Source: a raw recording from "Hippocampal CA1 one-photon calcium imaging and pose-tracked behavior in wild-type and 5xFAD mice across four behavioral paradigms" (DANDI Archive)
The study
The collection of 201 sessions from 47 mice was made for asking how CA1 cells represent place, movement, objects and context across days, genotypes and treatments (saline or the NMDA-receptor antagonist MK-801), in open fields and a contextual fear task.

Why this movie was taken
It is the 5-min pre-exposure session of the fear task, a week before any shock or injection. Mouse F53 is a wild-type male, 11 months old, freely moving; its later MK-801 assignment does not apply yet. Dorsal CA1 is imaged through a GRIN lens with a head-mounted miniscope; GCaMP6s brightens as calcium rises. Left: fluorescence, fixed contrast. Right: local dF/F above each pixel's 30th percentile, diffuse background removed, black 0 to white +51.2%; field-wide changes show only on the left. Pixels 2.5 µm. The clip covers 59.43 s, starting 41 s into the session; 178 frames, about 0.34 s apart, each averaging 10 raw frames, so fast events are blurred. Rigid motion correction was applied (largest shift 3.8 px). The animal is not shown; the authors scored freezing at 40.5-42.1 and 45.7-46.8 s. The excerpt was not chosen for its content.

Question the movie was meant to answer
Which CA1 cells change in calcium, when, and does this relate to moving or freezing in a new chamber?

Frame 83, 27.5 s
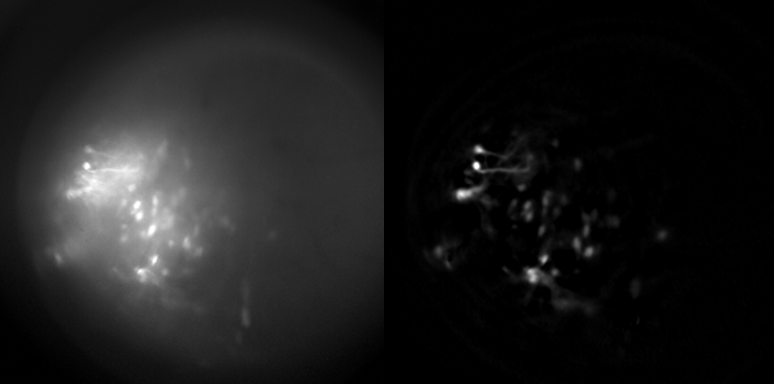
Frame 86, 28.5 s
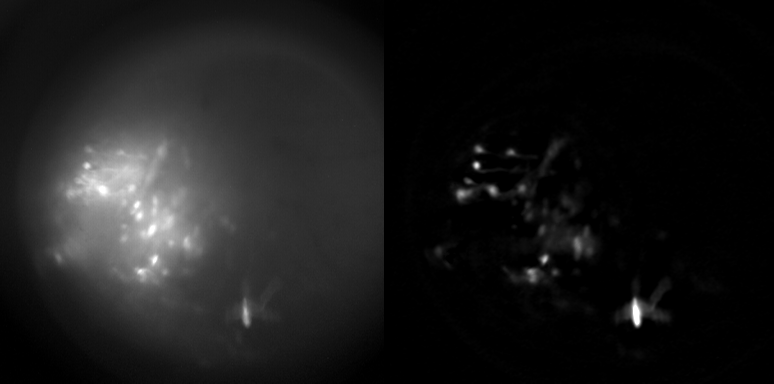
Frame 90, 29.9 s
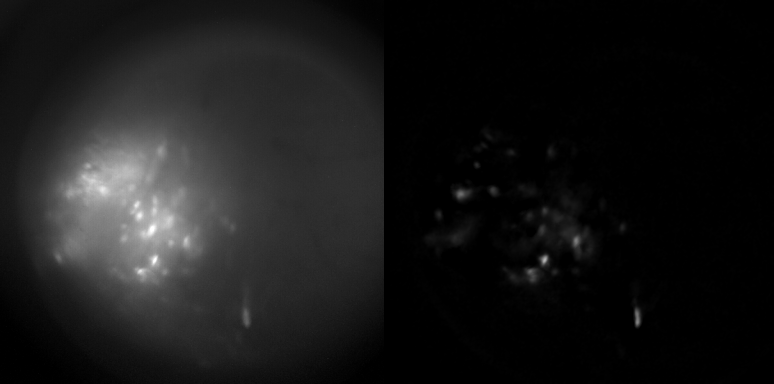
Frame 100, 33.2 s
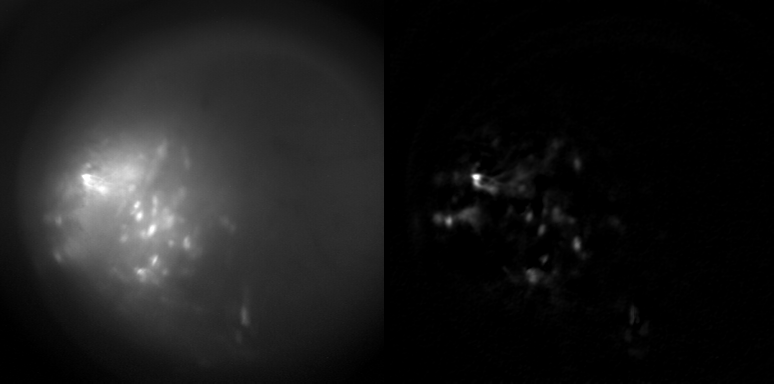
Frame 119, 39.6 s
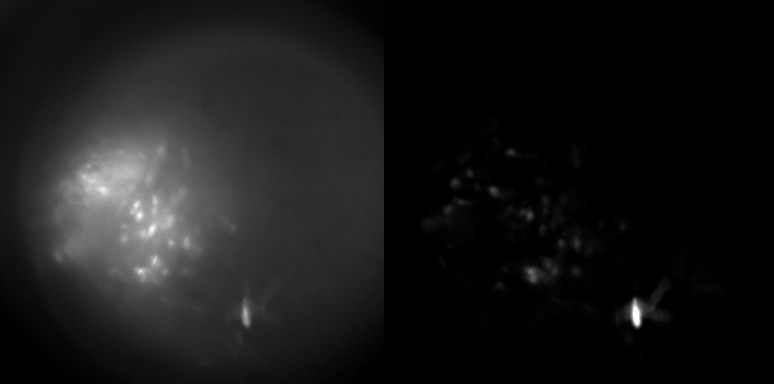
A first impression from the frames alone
A three-step activation order appears to repeat three times. Seen: at 27.5, 35.6 and 52.4 s the lower cluster is raised with its inward extension and several sharp central cells, while the elongated source is off. About 0.6-1 s later the elongated source bursts (28.5, 36.6, 53.1 s). The deeper cell and oblique band light with it or soon after (28.5, 37.3, and faintly at 54.1 s). The notes treat these as separate handovers. Inference: the mouse may be repeating a path through the chamber, so place fields fire in a fixed order, or an internally generated sequence is recurring. The lower-cluster event near 15.1 s is not followed by a strong elongated-source burst, and later elongated bursts lack the first step, so the order is not obligatory. The motif was picked after the fact from three repeats.

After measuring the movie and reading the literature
A recurring cell group, not a fixed sequence
In one mouse exploring a new chamber, a scattered group of hippocampal sources brightens together four times in a minute, each time as the brain shifts slightly under the lens, but the claimed three-step order does not hold over the minute or in the same mouse's later recording.

What could not be tested comes first: pose, path, rearing and the full session are not in this clip, so no behavioural cause is shown.

The reader saw lower cells, then an elongated source, then an upper cell and band, three times. The frames show this: the lower-cluster extension peaks at 27.5, 35.9 and 52.4 s, and the elongated source rises two frames later each time.

The first step is the firmest part. Across 67 sources the three patterns are alike (mean r 0.49; 0.36 without the lower cluster), and 14.8 s makes a fourth, where the elongated source hardly responded. The likeness survives removal of image shift and sharpness for all sources (0.34, p=0.003), but not clearly without the lower cluster (0.15, p=0.08).

The order is not established. Three of 5-6 peaks are followed at most settings, with p below 0.05 in 3 of 18; only 3 of 15 elongated onsets follow a peak. Some evidence favours the order: rise correlations reach p 0.006-0.04 in some tests, and three-step counts inside the active window are below 0.05 in 12 of 18 settings, though that window's only peaks are the reader's own three. The third step has no consistent lag to the second. In the same mouse's later session, with the same sources recognisable, one of nine peaks is followed, below chance.

Step one instead keeps time with something mechanical. The lens rim shifts 1-2 pixels against registered tissue and snaps back. All four snap-backs above one pixel meet the four ensemble peaks, but only four of ten above 0.7 pixel do. The later session repeats this weakly (p=0.03).

Could imaging have produced it? Partly. Averaging ten raw frames during movement blurs cells, and sharpness does fall with the ensemble (r=-0.33) and with displacement. Displacement itself explains at most 13% of the traces and the extension fades over about a second, which suits calcium. The elongated bursts are plainly visible in raw fluorescence. Choosing one minute and three repeats favours an apparent order.

I infer that a movement, perhaps rearing or a head turn, accompanies a real group (about 50%), with an optical main cause at about 30%. Nearest opened paper: PMC6971911, repetitive CA1 activity in a novel context. What is left as new is only the lens-shift coincidence, in one mouse. The three-step claim should be dropped.

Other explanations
1. Chance order of a frequent burster, selected from three repeats: about 60% as the account of step 1 to 2. For: 49% base rate, 12 of 15 onsets without step 1, no burst at 14.8 s, S3 failure. Against: constant two-frame gap, some rise tests at p 0.006-0.04, active-window three-step counts below 0.05 in 12 of 18 settings.

2. Tilt, focus or motion blur changes apparent brightness in step 1: about 30% as main cause, and likely some contribution. For: snap-back locking; sharpness index follows both displacement and ensemble; likeness outside the lower cluster falls to r 0.15, p=0.08 after regression. Against: sharpness falls rather than rises when sources brighten, is near its usual value at two events (27.5, 35.9 s), 0.34 (p=0.003) remains for all sources, fade lasts about 1 s. The index responds to 1 px blur in 15 of 15 blobs but cannot tell defocus from blur within the 10-frame average.

3. Repeated path with place fields in order: about 10-15%, untestable without pose; later steps and S3 do not keep the order.

4. Internal sequence: under 5%.

5. Registration pulled by bright sources: under 5%; opposite rims move the same way, tissue residual SD 0.12-0.15 px.

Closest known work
Nearest opened: PMC6971911 (passages): repetitive synchronous CA1 activity in freely moving mice in a novel context, GRIN imaging, 1-s windows. Same: a recurring CA1 pattern in a new context. Differs: protocadherin mutants; lens shift and ordered steps not seen in the passages read. Left as new: only the coincidence of pattern peaks with lens-brain snap-backs, in one mouse, cause untested.

PMC12517686 (passages): synchronous CA1 ensembles in novel exploration by voltage imaging, about 25 ms, theta-locked; much faster scale.

PMC9793868 (passages): ensembles by matrix factorisation in the same kind of pre-exposure task; about anaesthesia and reactivation.

PMC8775446 (keyword passages): CA1 in mice on a novel track; no repeated ordered motif in the passages returned. PMC9744181: no rearing passage found. PMC5089858 (abstract only): internally generated sequences in rats.

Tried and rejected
Lag correlations, raw and high-passed. Event counts with 18 settings. Rise cross-correlation with planted control. S3 replication of the order (none). Dust spot as motion marker (noisy). A failed tracking script, replaced. Sharpness control and regression, which went partly against a purely neural step 1. Locking of single sources to rim steps: 25-29% at p<0.05 in both F53 sessions and F41, 5-6% in F40 and F34; rim top-bottom agreement there was 0.36-0.64 except F41 (0.92), so this is weak evidence either way. Saturation 0.02-0.03% of pixels; no repeated frames. A flash in the right-hand background at 3.0 s is outside the events.

